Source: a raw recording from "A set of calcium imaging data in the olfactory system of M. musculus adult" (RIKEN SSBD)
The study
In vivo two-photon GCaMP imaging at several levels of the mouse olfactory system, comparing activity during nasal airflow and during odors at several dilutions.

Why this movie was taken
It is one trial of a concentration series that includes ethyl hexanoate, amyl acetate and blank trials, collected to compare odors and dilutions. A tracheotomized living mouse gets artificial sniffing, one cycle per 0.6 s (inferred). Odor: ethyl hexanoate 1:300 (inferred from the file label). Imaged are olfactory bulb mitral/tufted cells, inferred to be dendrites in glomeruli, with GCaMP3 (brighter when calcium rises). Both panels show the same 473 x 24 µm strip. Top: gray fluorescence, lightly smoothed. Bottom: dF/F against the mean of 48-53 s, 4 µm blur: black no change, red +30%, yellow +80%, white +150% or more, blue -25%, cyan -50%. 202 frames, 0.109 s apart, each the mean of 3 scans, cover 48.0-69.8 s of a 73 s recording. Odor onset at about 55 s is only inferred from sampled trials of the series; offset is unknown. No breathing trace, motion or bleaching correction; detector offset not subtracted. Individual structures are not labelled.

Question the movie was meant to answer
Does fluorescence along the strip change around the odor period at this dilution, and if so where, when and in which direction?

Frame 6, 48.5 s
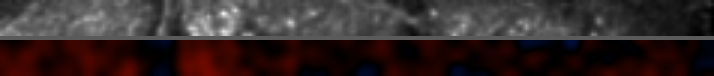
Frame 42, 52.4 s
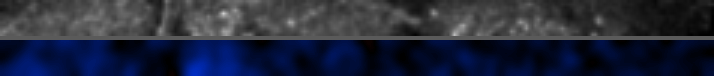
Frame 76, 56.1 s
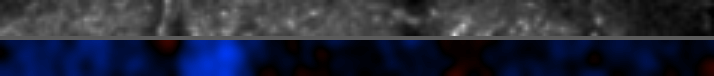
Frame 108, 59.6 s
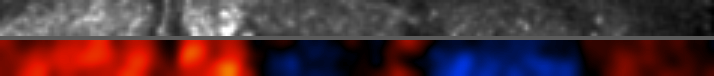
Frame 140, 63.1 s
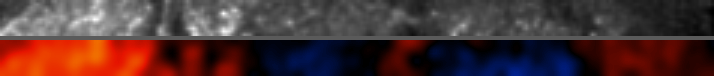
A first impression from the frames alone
Dip and lost sniff rhythm just before delayed excitation in a glomerulus that is later strongly excited. Seen: between about 56.6 and 57.4 s this neuropil sits below baseline for more than one sniff. The kymograph shows an almost unbroken low band where there had been one pulse per 0.6 s. It then turns into stepwise excitation from about 57.5 s. At 57.3 s it is still low while the bright patch has already recovered and the neuropil beyond the second gap is already suppressed. Inference: the glomerulus may first receive fast inhibition, or lose its airflow input, and be excited later, so its response is biphasic (suppression then excitation). If so, suppression is not confined to unresponsive glomeruli but reaches one with strong odor drive, and timing decides the outcome.

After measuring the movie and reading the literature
One sniff pulse drops out before odor excitation
In two of three trials with one odor, a patch of smell-relay tissue in a mouse's brain lost most of one airflow-driven calcium pulse just before the odor strongly excited it, while a few neighbouring spots were already switching on.

The tests that would decide the cause could not be run: there is no sensory-axon or glutamate signal, no airflow trace, and one trial per dilution. What follows is an observation in one strip of one mouse, with an inferred cause.

Air is drawn through the nose every 0.6 s, and most of the neuropil brightens once per sniff without odor. The first reader saw the left neuropil go flat and dark for over a sniff just before ethyl hexanoate 1:300 excited it. That is in the pixels. The pulse due at 56.95 s has a rise of -0.010, against 0.127 +/- 0.049 in the 14 before, and the next is 0.295. Allowing jitter, it is a third of normal, which 0 of 78 odor-free cycles reach. Motion and three-scan averaging do not produce it.

In this region the loss is clear in 2 of 3 ethyl hexanoate trials (1:300 and 1:2700, ratios 0.33 and 0.27). At 1:900 the ratio of 0.60 is within the odor-free range, and with amyl acetate 1:8100 it is 0.89. The columns nearest the first gap show little of it. In A the event is mainly a missing pulse: the trough is no deeper at 1:300 and only slightly deeper at 1:2700.

It is shared by neighbours, not by the whole strip. Regions C and D lose the pulse in 4 of 4 odor trials. In the ethyl hexanoate trials the second-gap cells switch on in that very cycle, and the bright patch still pulses. Odor therefore probably reached the nose, which argues against a skipped sniff. Onset timing is not clean: in amyl acetate the gap cells cross threshold one cycle later, and at 1:300 the bright patch does so one cycle earlier, while A still pulsed.

My inference is that the first effective odor sniff cancels airflow-driven activity in several regions and that A escapes one sniff later. Inhibition would do this; so would less sensory input. Glutamate imaging found that suppressed mitral/tufted calcium usually goes with less glutamate (PMC8059884), and strong lateral inhibition was reported as scarce (PMC6367436).

The nearest paper opened, PMC12236928, reports suppression of mitral/tufted cells of later glomeruli early in odor delivery. What is left is the single lost airflow pulse followed by excitation on the next sniff. I found no report of it, but the source paper was not available and its Figure 6 or S6 may show it.

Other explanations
1) Reduced sensory input on that sniff (weak odor suppressing the axons' airflow response), with no bulb inhibition: about 30%. For: little undershoot in A; PMC8059884 finds that suppressed MT calcium usually goes with less glutamate. Against: nothing here measures input; D does go below its troughs in 4 of 4.

2) A weakened artificial sniff at valve switching: about 12%. For: several regions lose the pulse together, and no airflow trace exists. Against: the bright patch pulses and the gap cells switch on in that cycle in 3 of 3 ethyl hexanoate trials; in amyl acetate A and E keep theirs (0.89, 0.99) while C and D lose it; no odor-free cycle of 78 has C and D both at half or less. Whether a valve switched in the blank is unknown.

3) Phase shift: A's pulses come 70-80 ms later during ethyl hexanoate. The jitter-tolerant measure still finds the loss at 1:300 and 1:2700. About 3% as the whole cause.

4) Chance, drift or sampling: about 5% for A across the two trials (0 of 78 odor-free cycles, simulation minimum 0.95). A at 1:900 can be chance.

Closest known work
Nearest opened: PMC12236928 (passages). Early-activated glomeruli drive their MT cells, and MT cells of later ones have mostly inhibitory responses early in odor delivery. Same: early elements win, later ones are suppressed. Left as new: one airflow pulse lost, then strong excitation on the next sniff, in one region of one mouse, 2 of 4 odor trials.

PMC8059884 (passages): MT cells show sequences of excitation and suppression within and across inhalations; biphasic glutamate signals in 3.5% of glomerulus-odor pairs; MT suppression rarely seen with excitatory glutamate. Same: mixed sign over sniffs. Differs: no lost airflow pulse before excitation found in the passages.

PMC6597857 (passages): artificial inhalation at 0.25 Hz with calcium imaging; phasic suppression by odor and even by clean air. Differs: no train of sniffs at this rate.

PMC6367436 (passages): strong lateral inhibition is scarce in MT cells, which counts against lateral inhibition as a broad cause.

PMC4219419 (passages): mitral responses often peak late; no dip first found.

PMC3610170 (passages): sniff-coupled global MT activity; no matching onset dip found.

PMC8578712, PMC6397952: abstract openings only.

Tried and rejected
Range within a 0.65 s window: at 1:900 the pre-onset minimum (0.071) is below the odor window (0.084), so it gives no support there. Fixed-phase rise: overstates the loss where phase shifts; replaced by a jitter-tolerant rise. z scores for A are modest (-1.8, -2.0, -0.8), because pulses vary; ranks and pooled counts were used. The cycle tested was first chosen by eye from the kymograph; a threshold on the gap cells then picked the same cycle in 3 of 3 ethyl hexanoate trials but the next one in amyl acetate, and the bright patch gives -1, +1, 0 and 0 cycles at 1:300, 1:2700, 1:900 and amyl acetate. E as a second dip-then-rise case: weak, since odor-free cycles reach 0.11. Motion, repeated frames and sampling: none fits. No monotonic dose trend in A (0.33, 0.60, 0.27).

